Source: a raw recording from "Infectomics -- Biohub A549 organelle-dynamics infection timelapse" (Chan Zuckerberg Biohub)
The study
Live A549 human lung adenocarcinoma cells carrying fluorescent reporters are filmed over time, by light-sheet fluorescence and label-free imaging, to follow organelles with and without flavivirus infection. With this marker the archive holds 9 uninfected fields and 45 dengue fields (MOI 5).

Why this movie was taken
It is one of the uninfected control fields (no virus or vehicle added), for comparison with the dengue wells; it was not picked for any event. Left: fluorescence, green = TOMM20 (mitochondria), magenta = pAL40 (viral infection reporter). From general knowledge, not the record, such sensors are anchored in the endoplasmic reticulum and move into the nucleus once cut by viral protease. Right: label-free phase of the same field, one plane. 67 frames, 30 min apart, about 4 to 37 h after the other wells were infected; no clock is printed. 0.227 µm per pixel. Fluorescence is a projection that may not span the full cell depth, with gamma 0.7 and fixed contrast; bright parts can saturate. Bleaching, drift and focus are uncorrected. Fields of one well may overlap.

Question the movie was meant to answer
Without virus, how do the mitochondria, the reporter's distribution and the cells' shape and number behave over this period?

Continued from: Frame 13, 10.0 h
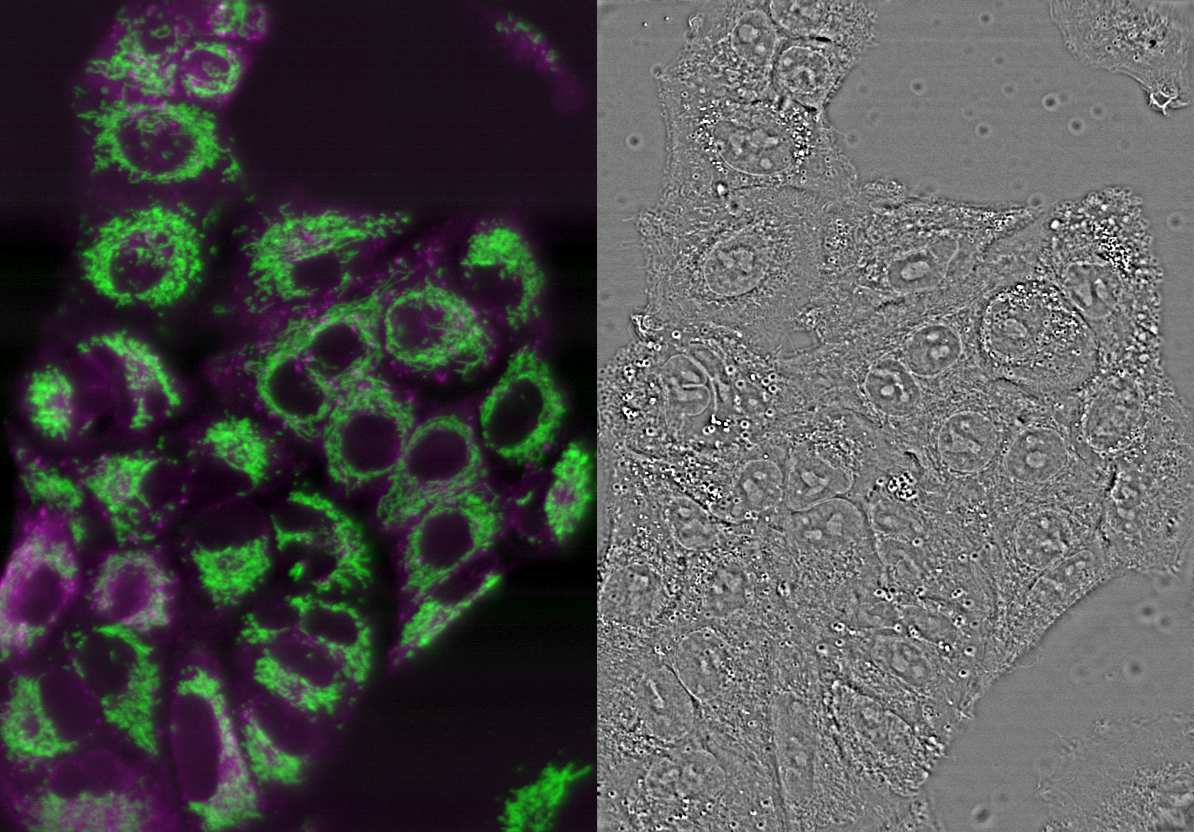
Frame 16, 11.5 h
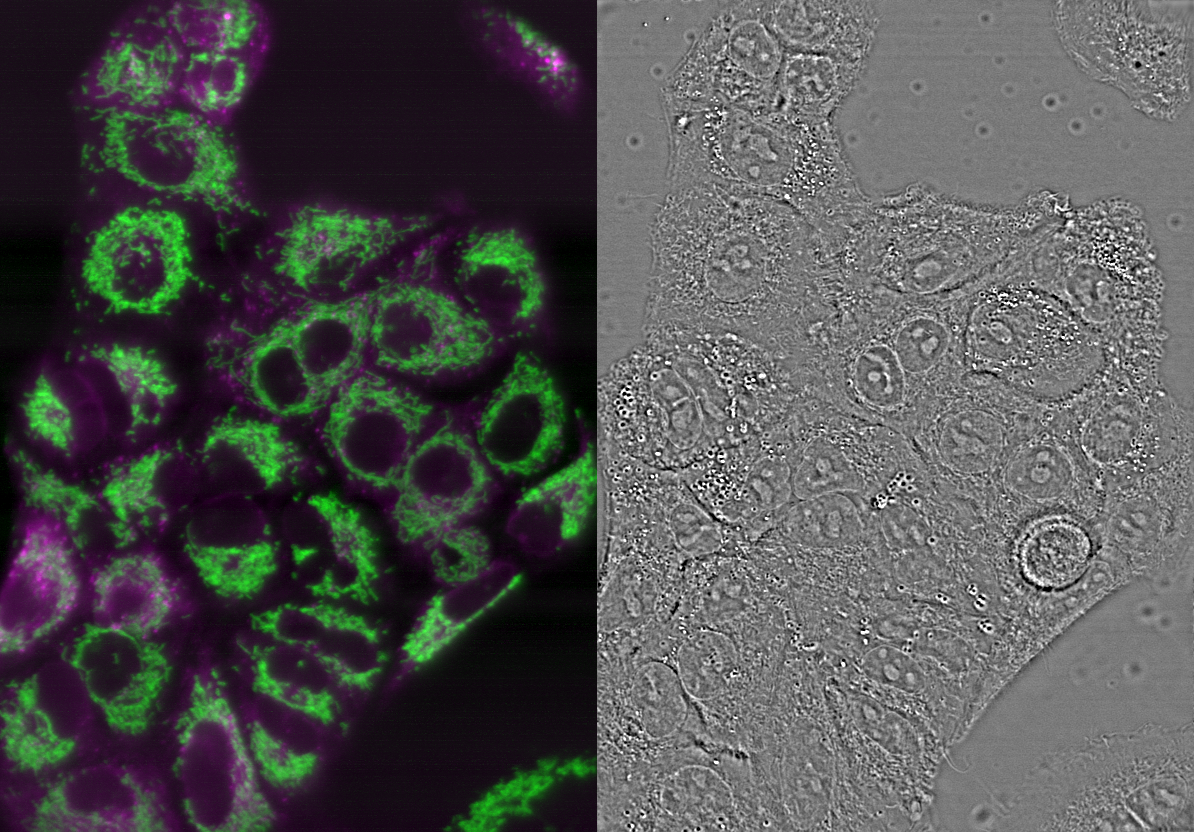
A third cell is probably entering mitosis, next to the strip-shaped daughter of the first division. Its mitochondria still stretched along a flat interphase nucleus at 11.0 h; by 11.5 h the cell is a refractile sphere and its tubules have collapsed into a small ring around a dark centre. Cortical tension and loss of adhesions are the likely drivers, as suggested for the first rounding. No chromosomes or furrow can be resolved, so division is not yet shown, but the neighbours stay spread and the rounded cell does not bleb.

The island finishes sealing itself: the last remnant of the enclosed hole is visible at 10.5 h and gone by 11.0 h, and tubules and reporter puncta from the adjoining cell then extend toward the closed site. The circular cell in the island's upper right did not go on to divide here: it broadened into an oval and its mitochondria fanned to one side, so its sharp outline at 10 h was more likely temporary compaction than mitotic rounding. In the lower left, another cell wrapped its mitochondrial crescent around its nucleus. Networks remain tubular, and interphase nuclei still largely exclude the reporter.

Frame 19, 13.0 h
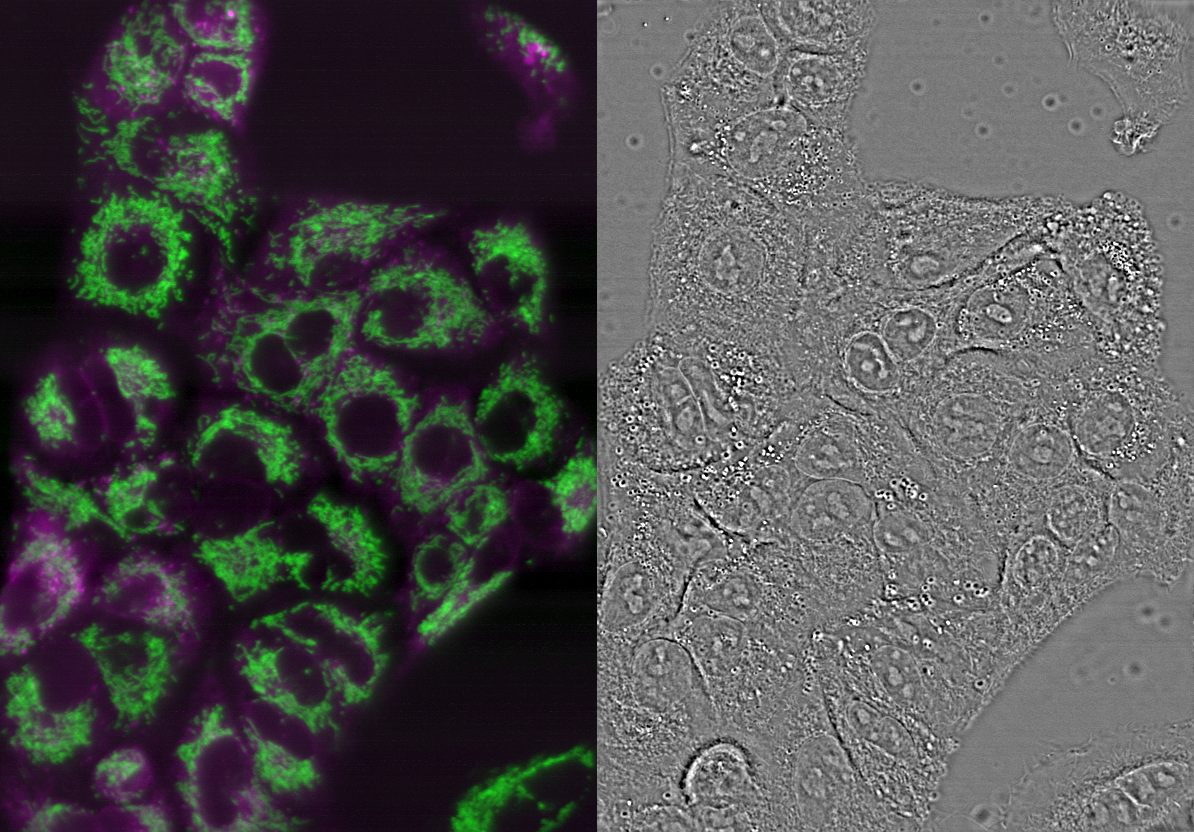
The cell that rounded next to the strip-shaped daughter has divided, confirming the third mitosis. By 12.0 h two refractile daughters had replaced it, each with a small ring of mitochondria. By 13.0 h both have flattened into the sheet with nuclei visible in phase and tubules around dark centres that exclude the reporter. The resealed nuclear envelope and regrown microtubules probably restore this layout.

A fourth cell, at the island's lower-left edge, rounded into a large refractile body by 12.0 h, mixing reporter with mitochondria. By 12.5 h two smaller mitochondrial patches had replaced it. This is probably another division, although one putative daughter is largely out of view.

In the central island, one cell's flat-edged mitochondrial cap spreads into an irregular patch, while networks elsewhere stay tubular. The isolated cell beyond the gap now ends in a crumpled, reporter-containing tip with few mitochondria, probably a local retraction or ruffle; its spread body argues against whole-cell death.

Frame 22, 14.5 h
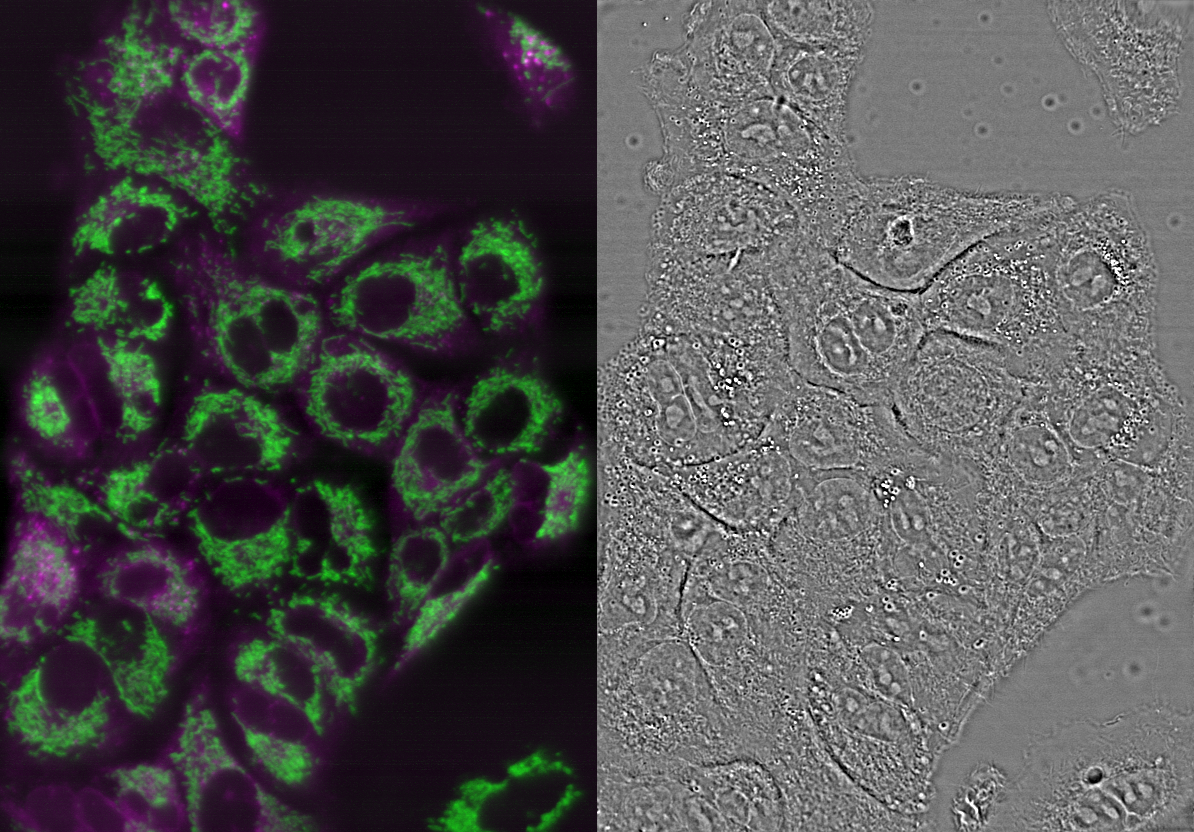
A fifth cell has divided: the second one down in the left-hand column, flat with a mitochondrial ring at 13.0 h. By 13.5 h it was a refractile sphere with retraction fibres, and its mitochondria had become short, separate pieces scattered around a small dark centre, probably chromosomes. In other cells, mitotic kinases activate the fission protein Drp1, helping to share mitochondria between daughters; that probably happens here. Two daughters lay apart by 14.0 h, and by 14.5 h they have flattened and gathered their mitochondria beside dark, probably nuclear, areas. Brief fragmentation can therefore accompany division without virus.

In the cell along the upper margin, a granular inclusion visible by 13.5 h becomes a ringed, vacuole-like body that displaces mitochondria by 14.5 h; engulfed debris or a swollen endolysosome could explain it. The isolated upper-right cell has lost its crumpled tip, supporting local retraction. Most interphase nuclei still exclude the reporter.

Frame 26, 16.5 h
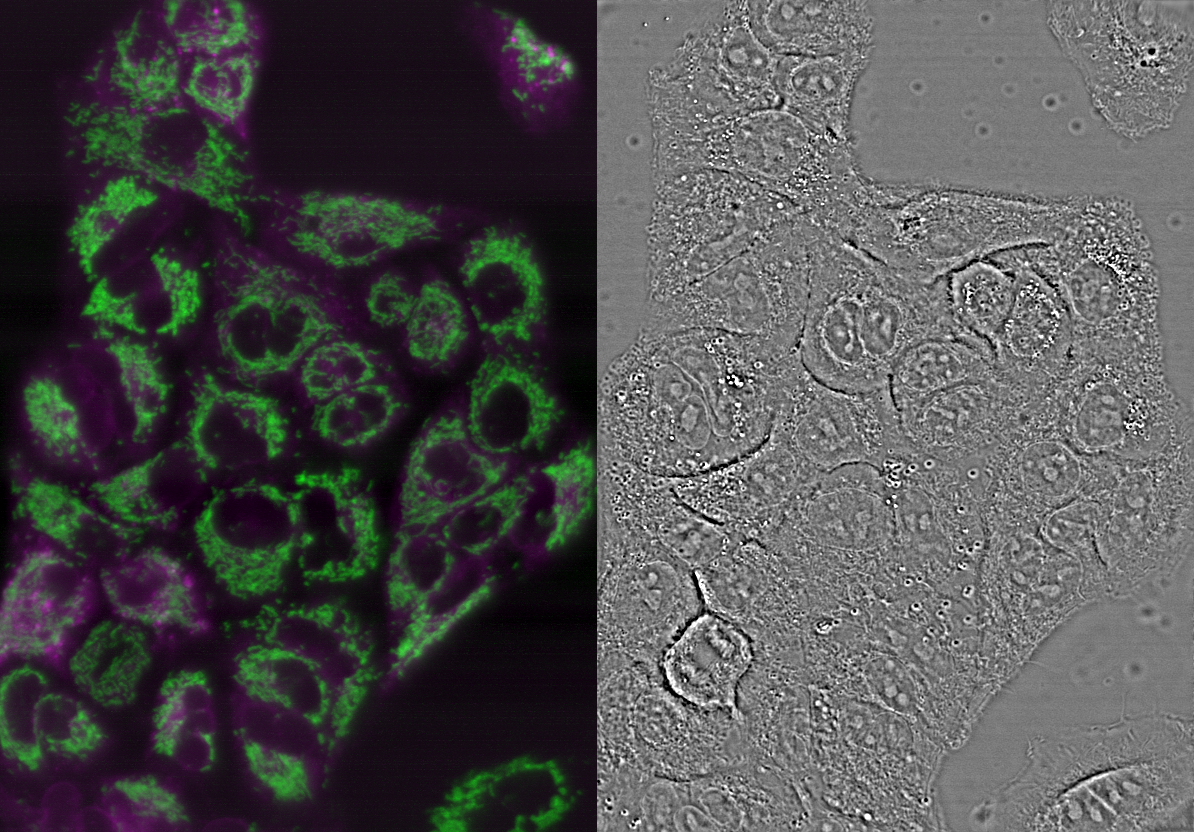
Division has become frequent: four cells probably complete mitosis in two hours and another has begun, so crowding is not yet stopping proliferation. The central cell with the mitochondrial ring rounded by 15.0 h, its mitochondria breaking into short pieces around a dark centre; by 15.5 h it was two daughters, now flattened side by side with tubules around reforming nuclei. Its upper-right neighbour rounded at 15.5 h and split by 16.0 h, and those daughters are still compact. Two cells low in the island gave rise to smaller cells over the same period, although one pair is partly out of view. Clustering like this could be chance or partly shared cell-cycle timing.

In the lower left, a cell with a ringed nucleus at 16.0 h is now refractile, its mitochondria flanking an elongated dark bar, probably aligned chromosomes.

The upper-margin cell's vacuole-like body has shrunk to granules and mitochondria have refilled its space, so that displacement was reversible. Reporter shows no lasting nuclear entry in the new daughters.

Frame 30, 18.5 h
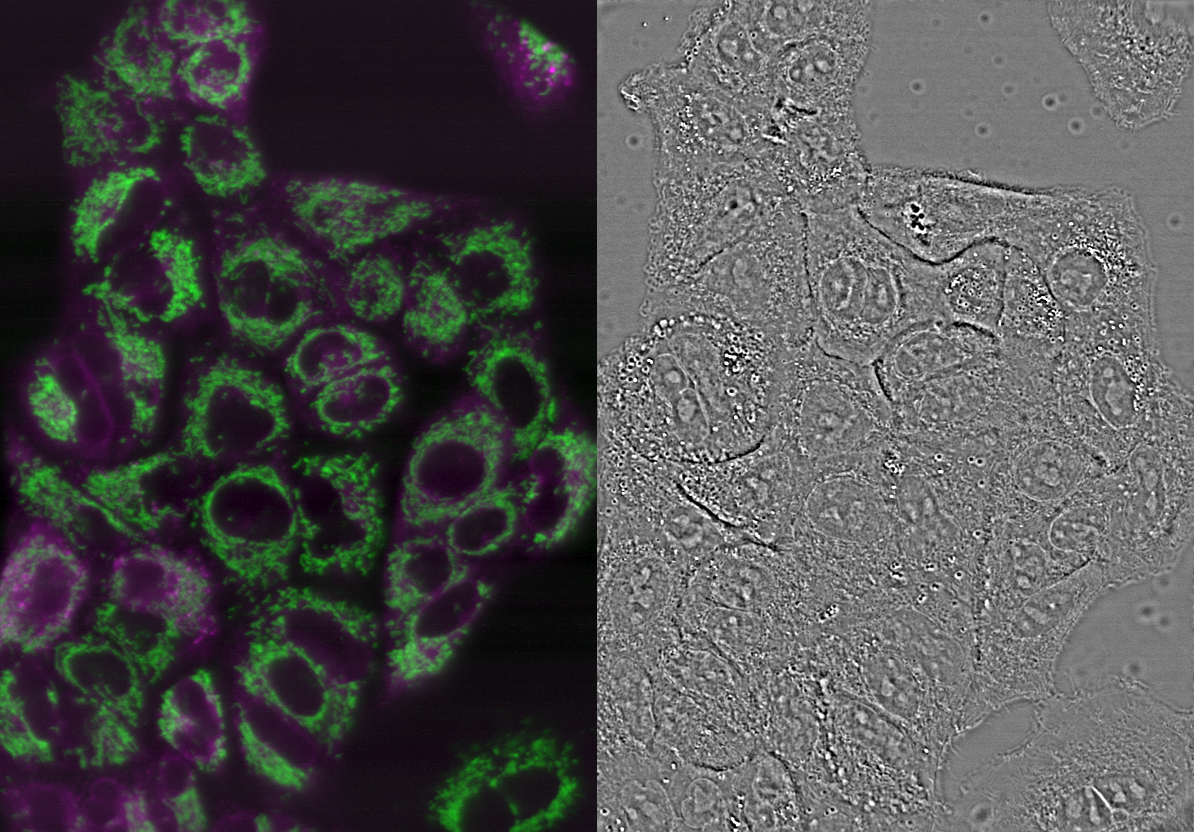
Two more divisions finish while the free margin keeps closing, so the sheet is still gaining both cells and area. The lower-left cell with the probable chromosome bar had split by 17.0 h, confirming mitosis, and its daughters now ring dark nuclei with mitochondria. In the upper-left column, a broad flat cell drew in its borders by 17.0 h, its mitochondria becoming fine and scattered. It was a refractile, constricted body at 17.5 h, probably furrowing, and two daughters by 18.0 h. Both have since respread, one with a crumpled tip at the outer edge.

At lower right, the isolated cell sends its lamella across the gap. Refractile folds, probably ruffles, appear at 17.5–18.0 h, and by 18.5 h it meets the island around a small enclosed space.

The cell just beneath the upper-margin cell keeps two nuclei inside one mitochondrial ring, so it is probably binucleate. In the right-hand cluster, one cell's mitochondria clear from over its nucleus. Interphase nuclei still largely exclude the reporter.

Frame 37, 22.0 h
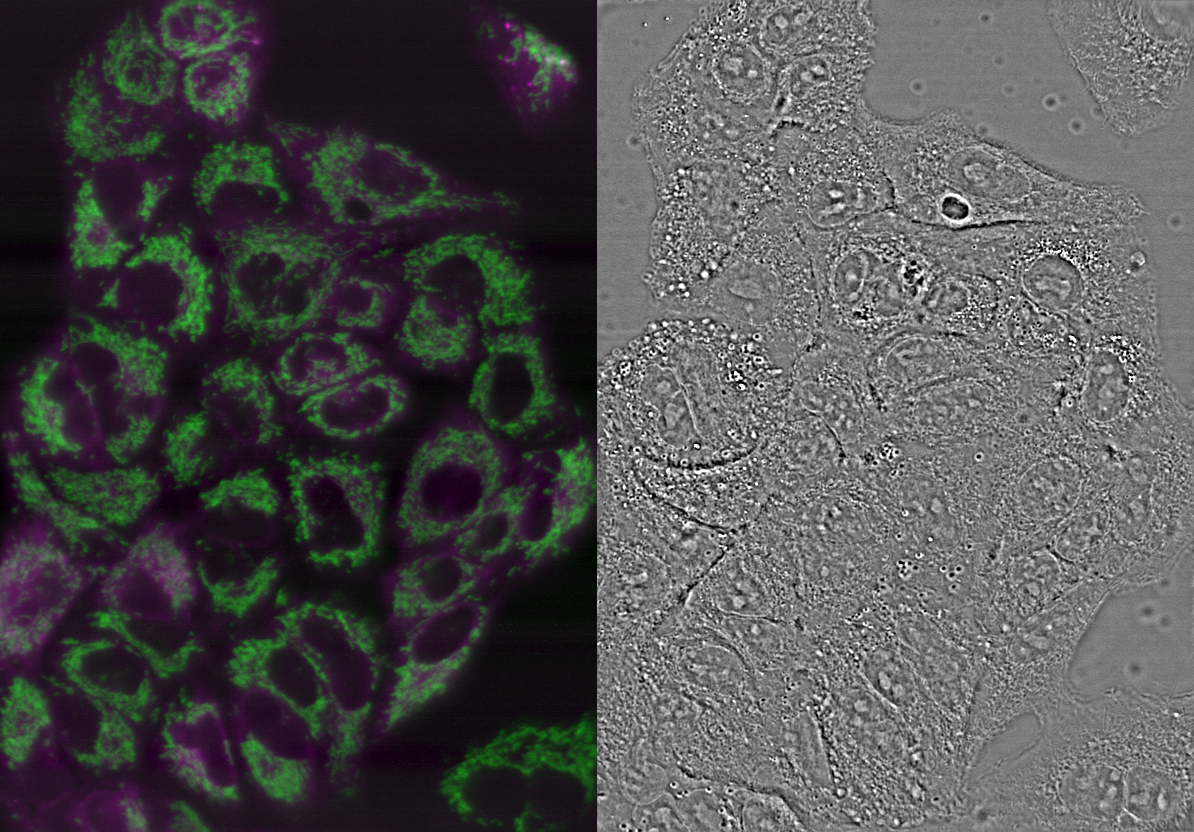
Two neighbouring central cells divide in close succession, so proliferation continues inside the sheet as well as at its edges. The ring-shaped cell, flat at 19.5 h, is a refractile sphere by 20.0 h with its mitochondria drawn into a small ring. Its upper-left neighbour, still undivided then, has also become two cells by 21.0 h. Both pairs flatten quickly, their tubules forming caps and arcs beside dark, probably nuclear, areas that exclude the reporter.

In the upper-margin cell, the granules become a round, ringed body again, and mitochondria leave a matching gap from 20.0 h, so the inclusion's earlier shrinkage was only temporary. An endolysosome processing engulfed material is possible. The cell nonetheless pushes its margin into open substrate. By 21.0 h a similar granular cluster lies in or over the binucleate cell, perhaps debris.

At lower right, the enclosed space has narrowed to a slit as lamellae advance. Networks remain tubular, and interphase nuclei still largely exclude the sensor.

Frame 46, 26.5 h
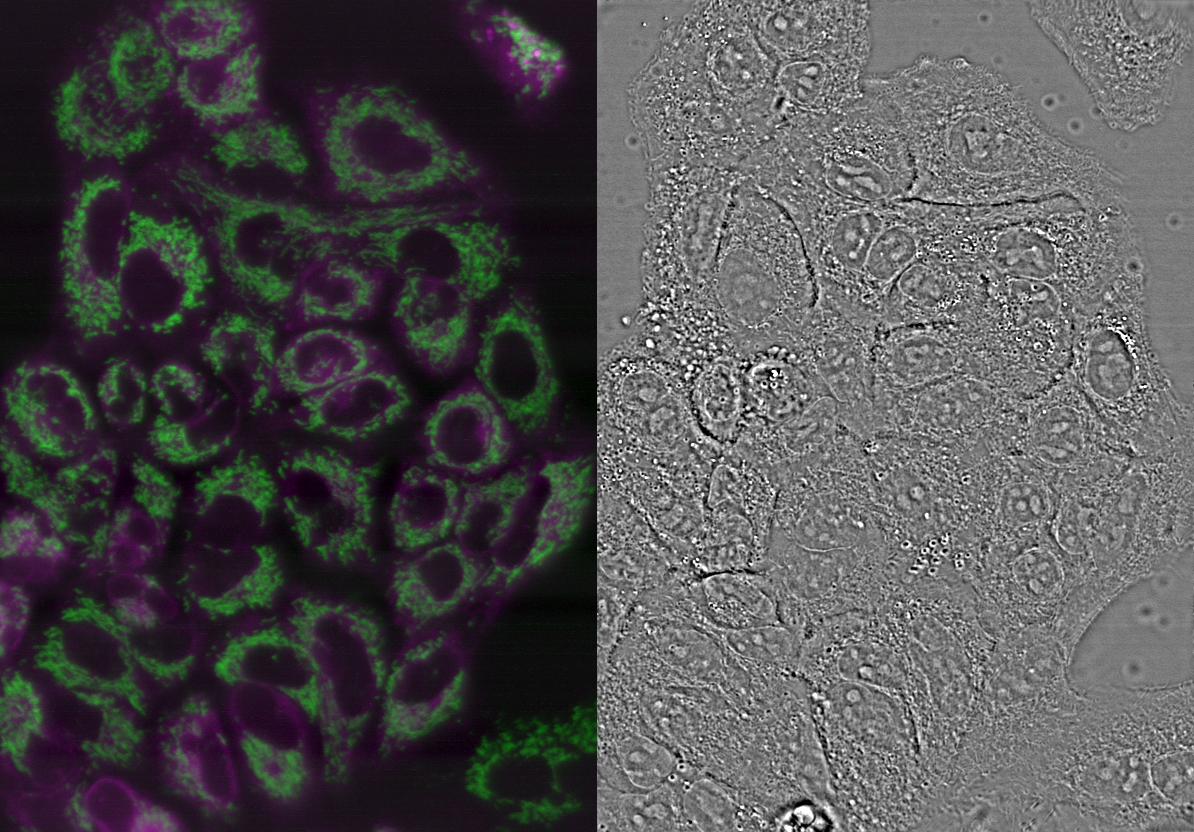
Division picks up again: five cells complete mitosis in 4.5 h, against two in the previous interval, so local crowding still does not arrest growth. A right-hand cell and one on the left, just below the two large facing cells, round by 23.0 h and split by 23.5 h. A reporter-rich cell at the left edge is round at 23.5 h and two by 24.0 h. Its bright neighbour follows, round at 25.0 h and two by 25.5 h. One of the large facing cells stays rounded from 24.5 to 25.5 h and is two by 26.0 h; that last pair is still compact. The bright mothers pass reporter to both daughters without clear nuclear accumulation, so expression level probably tracks lineage rather than cleavage.

The upper-margin cell clears its vacuole-like body by 24.0 h, and mitochondria refill the gap as its lamella broadens. The binucleate cell's inclusion also rounds, shrinks and disappears, consistent with endolysosomal digestion, and long tubules now align with its taut border.

Lamellae have sealed the lower-right slit. A knobbly refractile body at the lower edge could be debris or a dying cell; most networks remain tubular.

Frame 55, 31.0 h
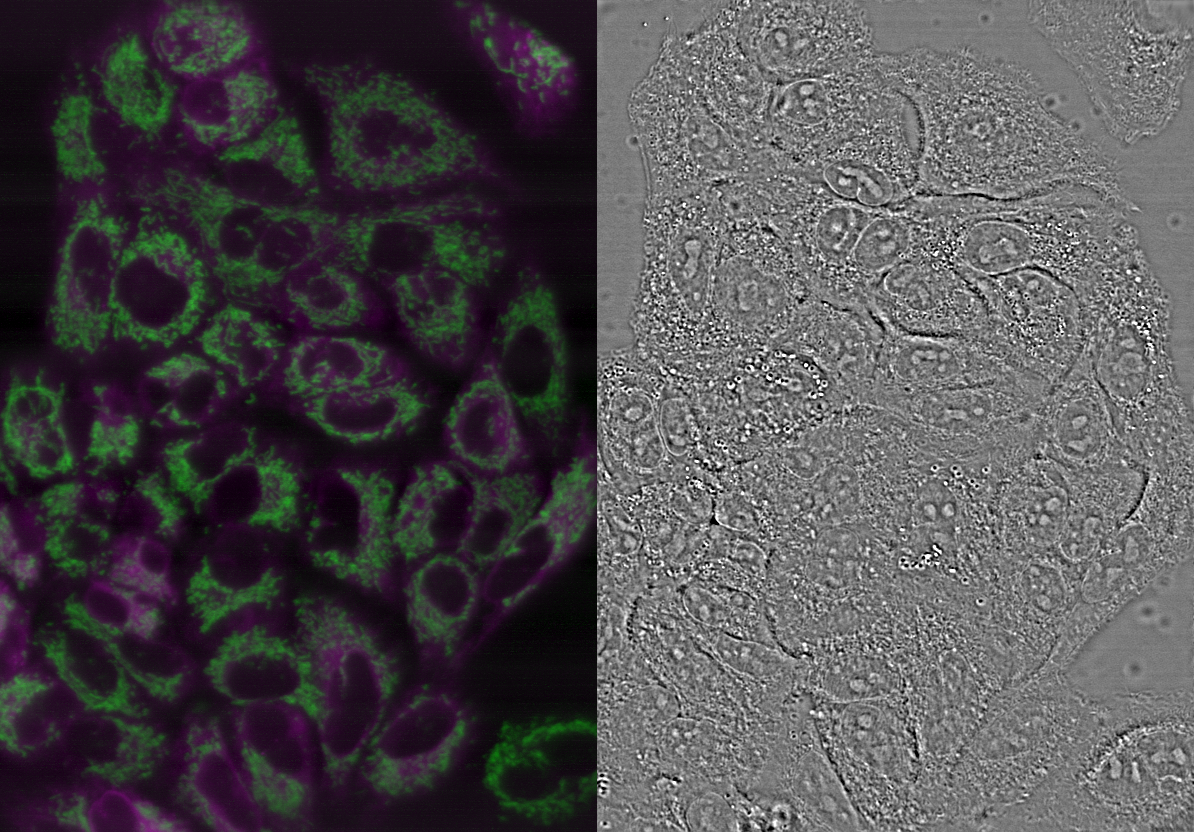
The sheet shifts from dividing to spreading: after five divisions in the previous interval, no cell clearly rounds or splits. Many cells are probably in G1 after recent division, though chance or early crowding could also explain the lull, and a quick mitosis could be missed. The compact pair on the left flattens by about 28 h, scattering its refractile vesicles around nuclei.

Above it, the larger facing cell completes a mitochondrial ring as its sharp border fades. In the mid-island facing pair, the upper cell gathers its cap into a dense patch by 29 h, then reopens it as a crescent beside its nucleus; a neighbour's ring becomes one-sided. These reversible, still tubular layouts fit microtubule transport during jostling.

The upper-margin cell has closed its notch with the top cluster, meeting it along a new border by 29.5–30 h. The binucleate cell's aligned tubules become less distinct, perhaps from reduced stretch or focus. The lower-edge refractile body persists, drifting partly in and out of view, its fate unclear. Most nuclei still exclude reporter; haze over a few is probably overlap.

